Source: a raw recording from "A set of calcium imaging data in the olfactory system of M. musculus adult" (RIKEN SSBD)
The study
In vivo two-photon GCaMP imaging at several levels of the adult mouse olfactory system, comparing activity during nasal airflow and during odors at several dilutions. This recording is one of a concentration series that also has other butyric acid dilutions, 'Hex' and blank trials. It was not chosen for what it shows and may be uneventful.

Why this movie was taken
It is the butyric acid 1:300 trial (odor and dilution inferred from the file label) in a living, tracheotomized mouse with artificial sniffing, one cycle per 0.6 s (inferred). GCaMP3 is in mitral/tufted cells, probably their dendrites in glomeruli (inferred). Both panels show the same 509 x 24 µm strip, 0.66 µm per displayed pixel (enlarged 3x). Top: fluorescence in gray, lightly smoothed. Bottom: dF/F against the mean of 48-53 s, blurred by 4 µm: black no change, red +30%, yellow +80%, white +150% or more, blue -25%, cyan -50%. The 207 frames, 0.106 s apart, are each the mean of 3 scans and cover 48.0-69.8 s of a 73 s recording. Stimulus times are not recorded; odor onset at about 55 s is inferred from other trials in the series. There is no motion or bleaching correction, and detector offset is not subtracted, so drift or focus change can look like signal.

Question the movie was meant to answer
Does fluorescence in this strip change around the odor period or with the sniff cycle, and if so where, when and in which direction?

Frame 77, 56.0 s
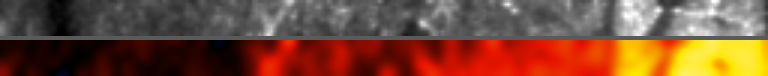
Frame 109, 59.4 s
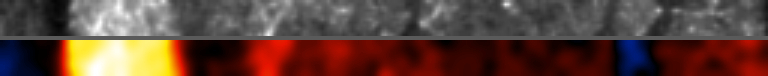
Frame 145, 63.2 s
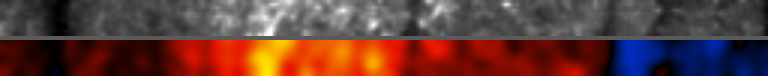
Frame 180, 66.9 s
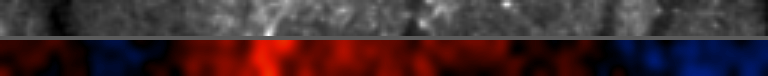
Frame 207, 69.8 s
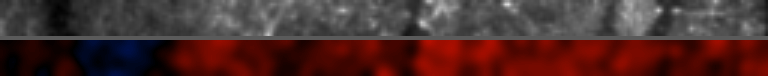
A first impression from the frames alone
Third group gains drive as odor probably ends; it may be tuned to falling concentration. Seen: the branching process is already active during odor, steps up at about 61.3 s and stays high until about 64.5 s. The late glomerulus empties and the far tufts drop over the same period. Inference: release from inhibition by the late glomerulus could cause this, as could an offset input. A third option is a non-monotonic concentration response, in which strong odor suppresses the sensory axons or recruits inhibition and the group is driven best as residual butyric acid falls through an intermediate level. The sharp step favours a circuit or valve event; the 3 s plateau fits slow odor clearance.

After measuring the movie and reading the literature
One glomerular zone brightens when odor ends
In one recording out of one at this odor strength, a patch of output-cell dendrites in a mouse's olfactory bulb that is moderately active during strong butyric acid becomes about 60% brighter, for about six sniffs, close to when the odor apparently ends; the cause is untested.

The step the first reader saw is in the pixels, but in one trial of one mouse, and the tests that would fix its cause cannot be run here: no second 1:300 trial, no recorded odor end, no varied duration, no recording of inputs or inhibition.

Seen: the group between the silent zone and the central gap holds dF/F near 0.5 during odor, jumps to 0.83-0.88 within one sniff at about 61.3 s, stays high for six sniffs and halves at about 64.6 s. All 14 of its 14 ten-pixel columns step, while none of the late, central, band or far-tuft columns do. Motion, saturation, gamma, detector offset and repeated frames do not explain it. Averaging and smoothing could soften it but not make it. The Hex response collapses and a weak blank signal ends at about 60.7-61.4 s, so placing it near odor end is an inference.

Several measurements limit it. Steps of the same size occur in this trial during the odor, at 55.9-56.5 s. The silent zone rises too, more slowly, and subtracting it leaves +0.21 over two sniffs but only +0.08 over six. The pre-step sniffs sit in a slight dip. The sustained step repeats in 0 of 4 other movies. At 1:8100 there is a two-sniff rise at the same time, but the late zone shares nearly all of it; 1:2700 has none, and instead rises earlier, inside the odor.

The reader's causes fare unevenly. Tuning predicted a stronger response to weaker odor; the response instead grows with concentration, 0.21, 0.37, 0.51, and never exceeds a cycle mean of 0.43 in the weaker trials. An optimum at an untested dilution between 1:2700 and 1:300 survives. Release from the late glomerulus is disfavored: the group rose when that glomerulus switched on, and fell while it stayed empty. An offset input remains possible.

The leading account, at about 45%, is release from another suppression imposed by strong odor, in the sensory axons or from glomeruli outside the strip. It is untested. A residual odor puff is the main rival.

The nearest paper opened, PMC3578271, reports calcium OFF responses in juxtaglomerular neurons; mitral/tufted spikes usually fall with decreasing concentration (PMC6397952). What is left as new is one output-dendrite group, already active in odor, that brightens further near its end. The source paper was not found. Repeats at 1:300 and 1:900 with varied duration, a recorded odor trace and sensory-axon imaging would decide.

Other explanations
1. Release from inhibition by the late glomerulus: about 10%. FOR: both change near odor end, at 1:300. AGAINST: when it switched on the group rose (0.21, 0.42, 0.51); the group's full step came with the late signal still at about 87% (1.93 of 2.22; indicator lag weakens this); the group fell at 64.6 s while the late zone stayed empty.
2. Static tuning to an intermediate concentration: about 10%. FOR: slow clearance could hold a preferred level for 3 s. AGAINST: steady response grows with concentration, 0.21, 0.37, 0.51 at 59-61 s for 1:8100, 1:2700, 1:300; the highest cycle mean after 56 s is 0.37 and 0.43 in the weaker trials against 0.88. A narrow optimum at an untested level between 1:2700 and 1:300 survives.
3. Valve transient or residual odor puff: about 20%. FOR: abrupt; far tufts show extra sniff peaks up to 61.4 s at 1:300; a brief broad rise at 1:8100 at the same time. AGAINST: blank third group 0/14 columns; six-sniff duration in one zone. A puff is not excluded.
4. True offset input (feedback or receptor off response): about 8%; not separable.
5. Spontaneous or slow state change not tied to odor end: about 5%. FOR: 1:2700 rises at 59 s without an event, and the silent zone and left edge also rise at 1:300. AGAINST: no baseline step approaches it (0.05 at most).
6. Motion, focus, saturation, processing: about 2%.

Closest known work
Nearest, PMC3578271 (opened at passages): mouse juxtaglomerular neurons with calcium OFF responses whose latency follows stimulus duration. Same: calcium rise at odor offset in the glomerular layer. Differs: synthetic dye, separate ON and OFF cells; here mitral/tufted dendrites (inferred) already active during odor brighten further. That difference, in one trial, is all that is left as new.
PMC6397952 (opened at passages): mitral/tufted spikes signal concentration change; 46 of 49 such responses rise with increases and fall with decreases. Same: history dependence in output cells. Differs: usual sign is opposite; concentration steps, not odor end.
PMC8127944 (opened at passages): glomerular mitral/tufted calcium follows plumes; excludes onset and offset.
PMC4219419, PMC4585128 (opened): no passage matched the offset terms.
PMC7335155 (opening only, a check, not opened): antagonism in sensory neurons, for mixtures.

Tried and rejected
Motion (shift 0.15 display pixel or less over 57-69.8 s, up to 0.3 against baseline), saturation (0.3%), gamma and detector offset, and exactly repeated frames (none): rejected. Averaging of three scans (0.106 s) and smoothing can blur the step but not create a 3.5 s plateau. The 48-69.8 s excerpt hides the earlier part and the last 3 s, so earlier such steps cannot be excluded. Strip-wide brightening: rejected for the two-sniff step at 1:300 (late, central, band and tufts fall), but the silent zone's slower rise accounts for much of the six-sniff difference if it is a shared signal. Static tuning at 1:2700 and 1:8100: rejected. Late-glomerulus release: disfavored. Positive control: the same step measure finds odor onset at 54.7-55.9 s in the odor trials and nothing of 0.12 or more in the blank.

